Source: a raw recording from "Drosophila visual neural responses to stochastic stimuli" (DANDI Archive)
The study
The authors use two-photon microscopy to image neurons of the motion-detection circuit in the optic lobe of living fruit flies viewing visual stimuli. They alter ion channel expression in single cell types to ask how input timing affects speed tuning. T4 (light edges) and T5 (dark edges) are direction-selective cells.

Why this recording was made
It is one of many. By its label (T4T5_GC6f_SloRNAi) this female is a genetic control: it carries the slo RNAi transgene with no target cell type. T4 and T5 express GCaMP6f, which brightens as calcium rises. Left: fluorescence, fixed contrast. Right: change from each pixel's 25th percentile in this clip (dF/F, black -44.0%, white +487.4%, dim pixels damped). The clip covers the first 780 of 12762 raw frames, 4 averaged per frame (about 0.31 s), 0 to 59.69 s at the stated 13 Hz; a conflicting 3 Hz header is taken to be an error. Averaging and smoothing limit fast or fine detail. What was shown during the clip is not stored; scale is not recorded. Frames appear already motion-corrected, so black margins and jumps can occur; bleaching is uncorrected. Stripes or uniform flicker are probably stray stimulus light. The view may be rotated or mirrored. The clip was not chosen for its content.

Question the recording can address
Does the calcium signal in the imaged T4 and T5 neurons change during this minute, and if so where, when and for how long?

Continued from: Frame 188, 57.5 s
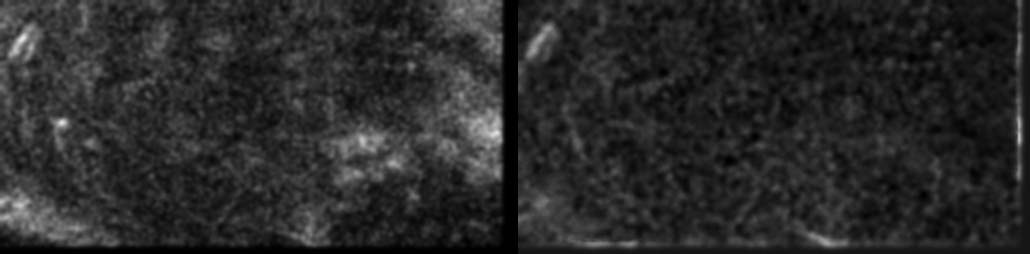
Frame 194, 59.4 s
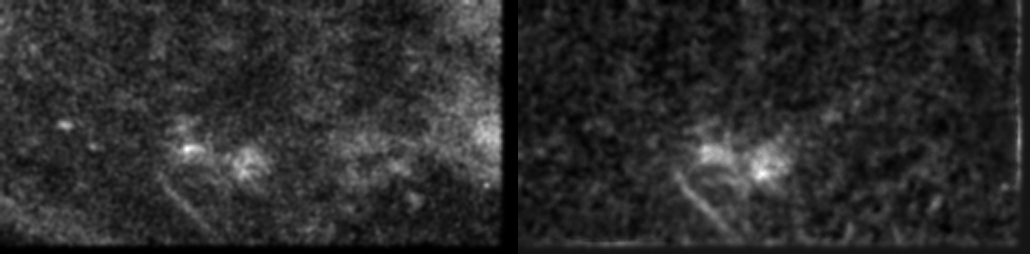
A new calcium wave crosses the T4/T5 population along the path of the first two, opposite to the third and fourth, so both orders of recruitment recur. GCaMP6f rises weakly below the ring-shaped patch at 58.5 s and strongly at 58.8 s, there and at one intense spot on the patch's lower margin. By 59.1 s these sites are fading and a branched group between patch and puncta is raised. By 59.4 s that group has filled into a rounder cluster, and a neighbour nearer the puncta and an oblique strand below have joined it. Successive drive to neighbouring terminals or arbors, as from a moving edge, would fit, though the stimulus is unknown.

The far-corner pair fades by 58.5 s, and the ring-shaped patch brightens diffusely at 57.8 s and dims again before its strong rise at 58.8 s. Weak activity at several sites thus came before the ordered sequence, as in the first episode, so the two stages may belong to one stimulus. The field shifts slightly at 58.8–59.4 s, much less than the active site moves, so translation cannot explain the order. The wave is still under way at this point.

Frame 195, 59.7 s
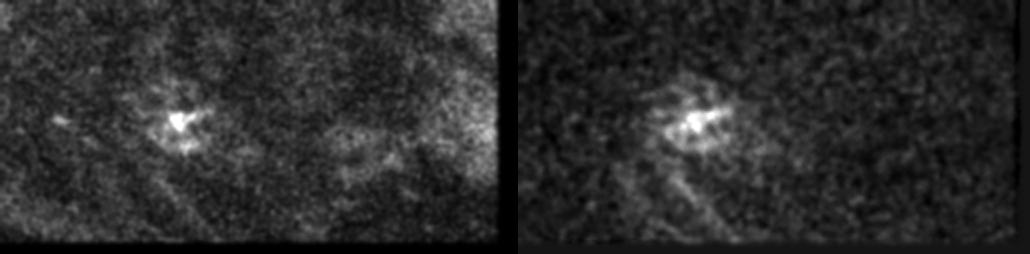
The calcium wave moves on to its next group of T4/T5 processes, bending away from the lower edge as the first two waves did. The rounder cluster of 59.4 s is almost at baseline by 59.7 s. A lobed, branched group farther from the lower edge and toward the puncta's side now holds a saturated core with weaker arms around it, probably closely packed terminals or arbors of newly driven cells. The oblique strand below weakens and spreads but stays raised.

The field shifts slightly and the inner punctum dims, but the active site moves much farther than the puncta, so translation cannot explain the handover. A loss this complete in 0.3 s is fast even for GCaMP6f, so a focus tilt may contribute.

The clip ends mid-wave. Over the minute, calcium probably rose in local sequences separated by rest, three in one order and two reversed, as repeated moving stimuli could produce, though none is recorded.

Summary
T4 and T5 neurons compare delayed signals from neighbouring points in visual space, and calcium rises when a cell's preferred motion crosses its field. From other work, their axons enter one of four lobula plate layers by preferred direction [PMC5582866], and the plate maps visual space, so a moving edge should drive neighbouring groups in turn. Here the population was mostly quiet, apart from a small flash at 0.3–1.5 s. A lower-corner rise began at 8.0 s, then activity passed from the ring-shaped patch toward and beyond the puncta (10.5–13.8 s). A second wave took a similar path at 22.5–25.5 s. A third ran the opposite way at 32.3–35.1 s, ending in the patch, and a fourth followed in the same reversed order at 44.6–46.8 s, with weak activity near the patch to about 48.6 s. After a new corner rise at 56.3–57.5 s, a fifth wave in the first direction was under way from 58.5 s to the end. Repeated moving stimuli, in two opposite directions, would probably explain this. The intact slo channels are inferred from genotype.

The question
Largely answered. Calcium very probably changed, in ordered local waves that each crossed the main path in about 2 s, within episodes of roughly 3–7 s separated by rests. The 12.0 s frame shows an active cluster inward of the puncta and farther from the lower edge; 23.7 s shows a cluster between puncta and patch, and 59.7 s shows one at nearly the same site. At 34.5 s the activity is a small spot beside the patch, and at 34.8–35.1 s it is in the ring. The active site travelled some forty times farther than the largest field shift, so translation cannot explain it. Chance focus shifts are unlikely, because two other control flies show activity at similar recording times, but focus may still affect thin strands. Stimulus, neuropil layer and cell identity are unknown, averaging limits onset and decay times, and all times depend on the 13 Hz assumption.

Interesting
The order of recruitment reversed in the third and fourth waves. Opposite motion might drive cells preferring opposite directions, in different lobula plate layers. I am confident of the order, not the cause. Presenting edges in known directions while imaging identified layers would test it.

An even background, equal in dim and bright tissue and so probably stray stimulus light, rose near 8, 32 and 56 s and fell near 24.5 and 48.5 s. The first, third and fifth waves came on rising light, the second and fourth close to falling light. Perhaps a light edge and later a dark edge swept the same way, driving T4 and then T5. Confidence is moderate for the timing, low for the cell types. Stimulus records, or labelling T4 and T5 separately, would test this.

The lower-corner patch rose strongly around 8.3–9.8, 12.6–13.2, 32.6–32.9 and 56.9–57.2 s, but barely in the second and fourth waves, when light was falling. It may contain cells preferring light edges, or another direction or visual field location. Confidence is low. Mapping receptive fields and edge polarity there would test this.

